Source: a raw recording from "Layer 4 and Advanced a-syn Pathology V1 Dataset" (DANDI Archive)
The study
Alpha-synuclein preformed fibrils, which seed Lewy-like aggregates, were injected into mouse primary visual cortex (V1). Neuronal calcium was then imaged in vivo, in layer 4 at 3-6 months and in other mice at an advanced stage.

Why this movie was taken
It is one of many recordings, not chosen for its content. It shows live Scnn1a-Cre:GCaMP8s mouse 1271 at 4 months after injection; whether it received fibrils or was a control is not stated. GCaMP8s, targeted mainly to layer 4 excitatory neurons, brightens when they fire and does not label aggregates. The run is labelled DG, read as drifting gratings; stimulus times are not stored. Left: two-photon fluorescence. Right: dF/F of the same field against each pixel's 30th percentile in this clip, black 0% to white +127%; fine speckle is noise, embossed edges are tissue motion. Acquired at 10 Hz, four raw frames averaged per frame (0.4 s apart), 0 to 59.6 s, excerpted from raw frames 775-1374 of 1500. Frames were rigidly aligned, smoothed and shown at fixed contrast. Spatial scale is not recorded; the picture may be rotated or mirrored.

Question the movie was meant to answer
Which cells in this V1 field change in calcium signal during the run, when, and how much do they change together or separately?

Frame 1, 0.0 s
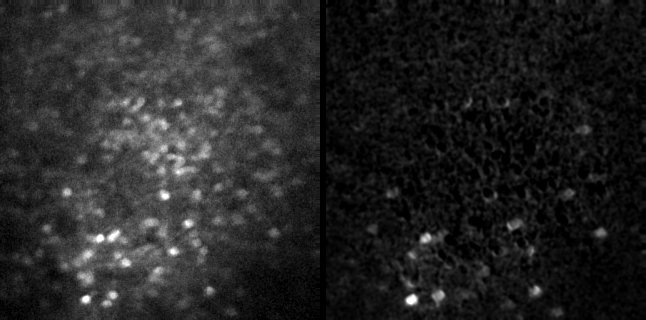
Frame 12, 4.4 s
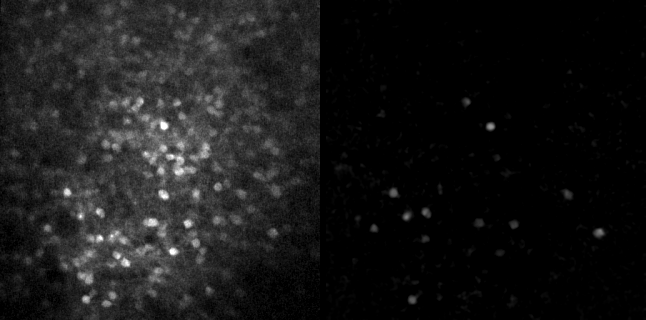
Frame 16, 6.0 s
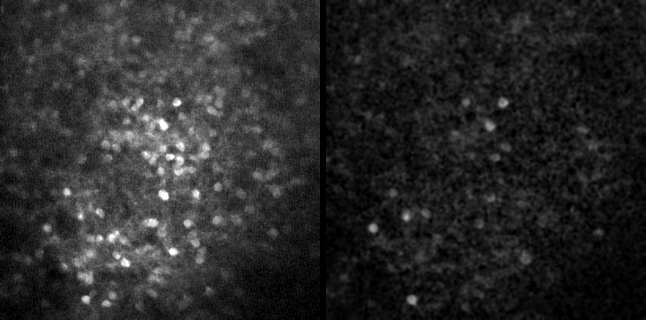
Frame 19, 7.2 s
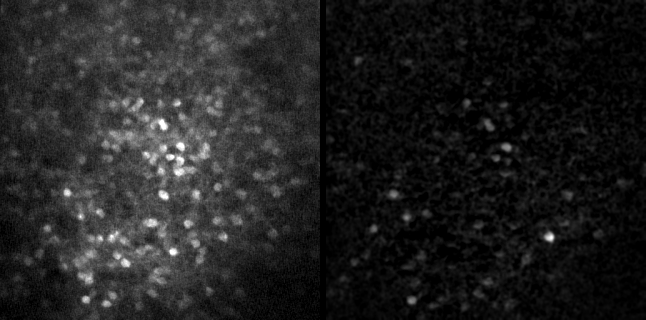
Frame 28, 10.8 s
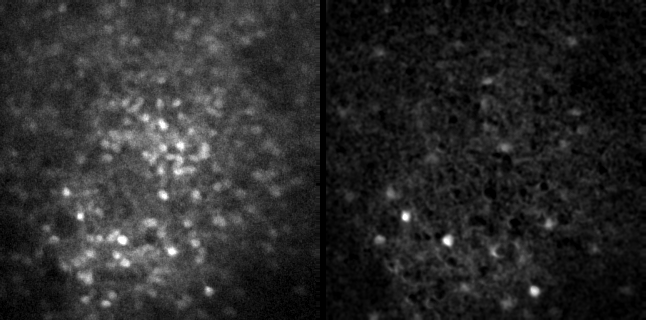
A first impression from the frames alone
Group members that fire together after 48 s seem to have fired one at a time earlier. Seen: somata at closely matching positions are bright largely alone at 0 s (the strongest late soma), 10.8 s (the late-joining third cell) and 28.8-31.6 s (a member of the touching pair). All are bright together at 52.8-57.6 s. The notes treated these as unrelated cells. If they are the same neurons, the group is not a fixed unit: each member can be recruited alone, and some later drive unites them. Inference: they may have different tuning but share one effective stimulus, or recurrent excitation or arousal may bind independently driven neighbours. Identity is matched by eye and the field shifts slightly after about 48 s, so neighbouring cells could be confused.

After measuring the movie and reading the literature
Neighbouring cells fire apart, then overlap once
In a mouse visual cortex recording, three neighbouring nerve cells that glow together once near the end had each glowed without the other two earlier, a pattern that is also common among far-apart cells in the same field.

Three of the four neurons in a late-glowing group (A, B1 and C; not B2) also glowed earlier without the other two. This is one joint episode in one movie. Whether a stimulus, arousal or local wiring unites them could not be tested: grating times, behaviour and the other 900 raw frames are missing.

Identity holds. After registration to about half a pixel, early and late centres agree within about half a pixel where unclipped; later B1 fits wander by 1-1.5 pixels in the clipped overlap with B2. Early and late footprints correlate at 0.95 (C), 0.89 (B1) and 0.80 (A), and focus does not change lastingly at 48 s. A cell directly above or below remains possible.

The reader's timing needs correcting. C fires alone at about 10-12 s and B1 nearly alone at 28-33 s. At 0 s A is accompanied by B1 and probably B2; it is alone only at about 1.2-4.5 s, in the tail of an event cut by the excerpt. The trio's solo periods survive six thresholds; the weak B1 signal at 0 s does not survive the strictest three. Late, A, B1 and B2 start at 48.0-49.2 s and C at 53.2 s. The plateau is display clipping, and averaging hides order below 0.4 s.

The pattern is not special to neighbours. A joint episode plus a solo episode for every member occurs in 2 of 79 near triplets and 2,122 of 114,397 far ones (2.5% and 1.9%). Pairs of this kind occur in all five other movies, at similar near and far rates. In the late window 18 of 104 active cells are on and are not detectably clustered (p 0.14 and 0.16).

Evidence against the ordinary reading: joint episodes alone are commoner in near triplets (11 of 79 against 4.1%), although 4 of the 11 are this selected group; the four-cell overlap exceeds circular shifts (p 0.001), although it was selected for co-firing; near pairs exceed shifts in 2 of 6 movies; and A and B1 overlap twice. Against arousal as the whole cause, field activity was 16% while C fired alone and 19% late.

The best reading, an inference, is separately driven layer 4 neurons that overlap once. No fibril effect can be claimed. The record does not report the pattern and no source paper was found. Changing membership of coactive V1 groups is published for layer 2/3, and weakly clustered tuning with broad layer 4 responsiveness predicts it. What remains is a local example and not a new principle.

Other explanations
1. One effective grating for all members (about 15% as sole cause; untested). For: a rhythm near 4 s in 3 of 3 grating movies (p at 4.0 s 0.035, 0.035, 0.001) and 0 of 3 spontaneous ones (0.24, 0.14, 0.54). Against: 4.0 s was chosen after seeing the data; a period scan is significant in 1 of 3. A and B1 stay on over 10 s and C is 4.8 s late.

2. Arousal or field-wide gain (about 25%, may add to the best explanation; untested). For: under the strict detector the active fraction rises from about 2-4% to 23%. Against: with the looser detector, excluding the group, activity is 19% late but already 16% while C fired alone and 15% at 0-4.8 s, so field activity does not by itself predict joining.

3. Local recurrent binding (about 10%; untested). For: near-pair joint episodes exceed circular shifts in 2 of 6 movies (p 0.007, 0.003; others 0.06-0.66) and near triplets are jointly on more often. Against: near and far pairs are similar (0.327 vs 0.284 main; 0.280 vs 0.231 other2; near lower in other3 and other6); late cells are not clustered; C's lag is seconds.

4. Different cells mistaken as the same (under 5% for A, B1, C). Against: checks. A cell directly above or below cannot be excluded in one plane.

5. Bleed-through or neuropil (under 5% for A, B1, C; likely enough for B2 early that B2 is not claimed). Background does rise at 49-54 s.

6. Display and averaging. Clipping makes the flat plateau and may deepen dark nuclei; it does not create the onsets. Four-frame averaging hides order below 0.4 s. The excerpt cuts A's first event and hides 900 of 1500 raw frames.

7. Fibril effect: cannot be assessed; treatment unknown.

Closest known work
Nearest: PMC8376248 (eLife 2021; opened, passages). Same: two-photon imaging of mouse V1; coactive groups are not fixed units: about 50% of neurons belong to one stable ensemble, under 20% to more than one, and some leave or change. Differs: layer 2/3, across days, whole-population statistics, no adjacent trio. Left as new: only that one adjacent layer 4 trio shows separate and joint episodes within a minute; not a new principle.

PMC4974656 (2016; opened, passages). Same: tuning of nearby mouse V1 cells is only weakly clustered, which predicts separate firing. Differs: known flashed gratings, no co-firing episodes.

PMC7092962 (2020; opened, passages). Same: two-photon grating imaging reaching layer 4; about 90% of cells respond and tuning is broad, so overlapping drives are expected. Differs: no group co-firing.

PMC8643497 (2021; opened, passages). Same: fibril model, awake two-photon imaging; correlations rise during whisking and not when stationary. Differs: somatosensory layer 2/3, striatal seeding, 9 months.

PMC11015011 (2024; abstract only). Same: stimulus-related V1 ensembles. Differs: concerns inactivated cells.

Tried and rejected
- Strict triplet detector: 0 joint-plus-solo triplets in main, but it failed its positive control (B1 and B2 merged, B1 on for 5 frames). Not used as a negative for triplets; a check recovers A-B1-C and one other triplet (28,260; 39,253; 17,256) among 11 joint triplets.
- Field-wide rise as the explanation: clear in a check, much weaker in a check (19% late, 16% during C's solo event). Downgraded.
- Unsaturated core pixels for late amplitude: none for A or B1.
- Whole-clip correlations: dominated by the clipped late event.
- 4 s cadence: scan significant only in other3 (p 0.004; main 0.35, other2 0.59). Not used to assign stimuli.
- A at 11.6 s as joint with C: motion-distorted neighbouring frame.

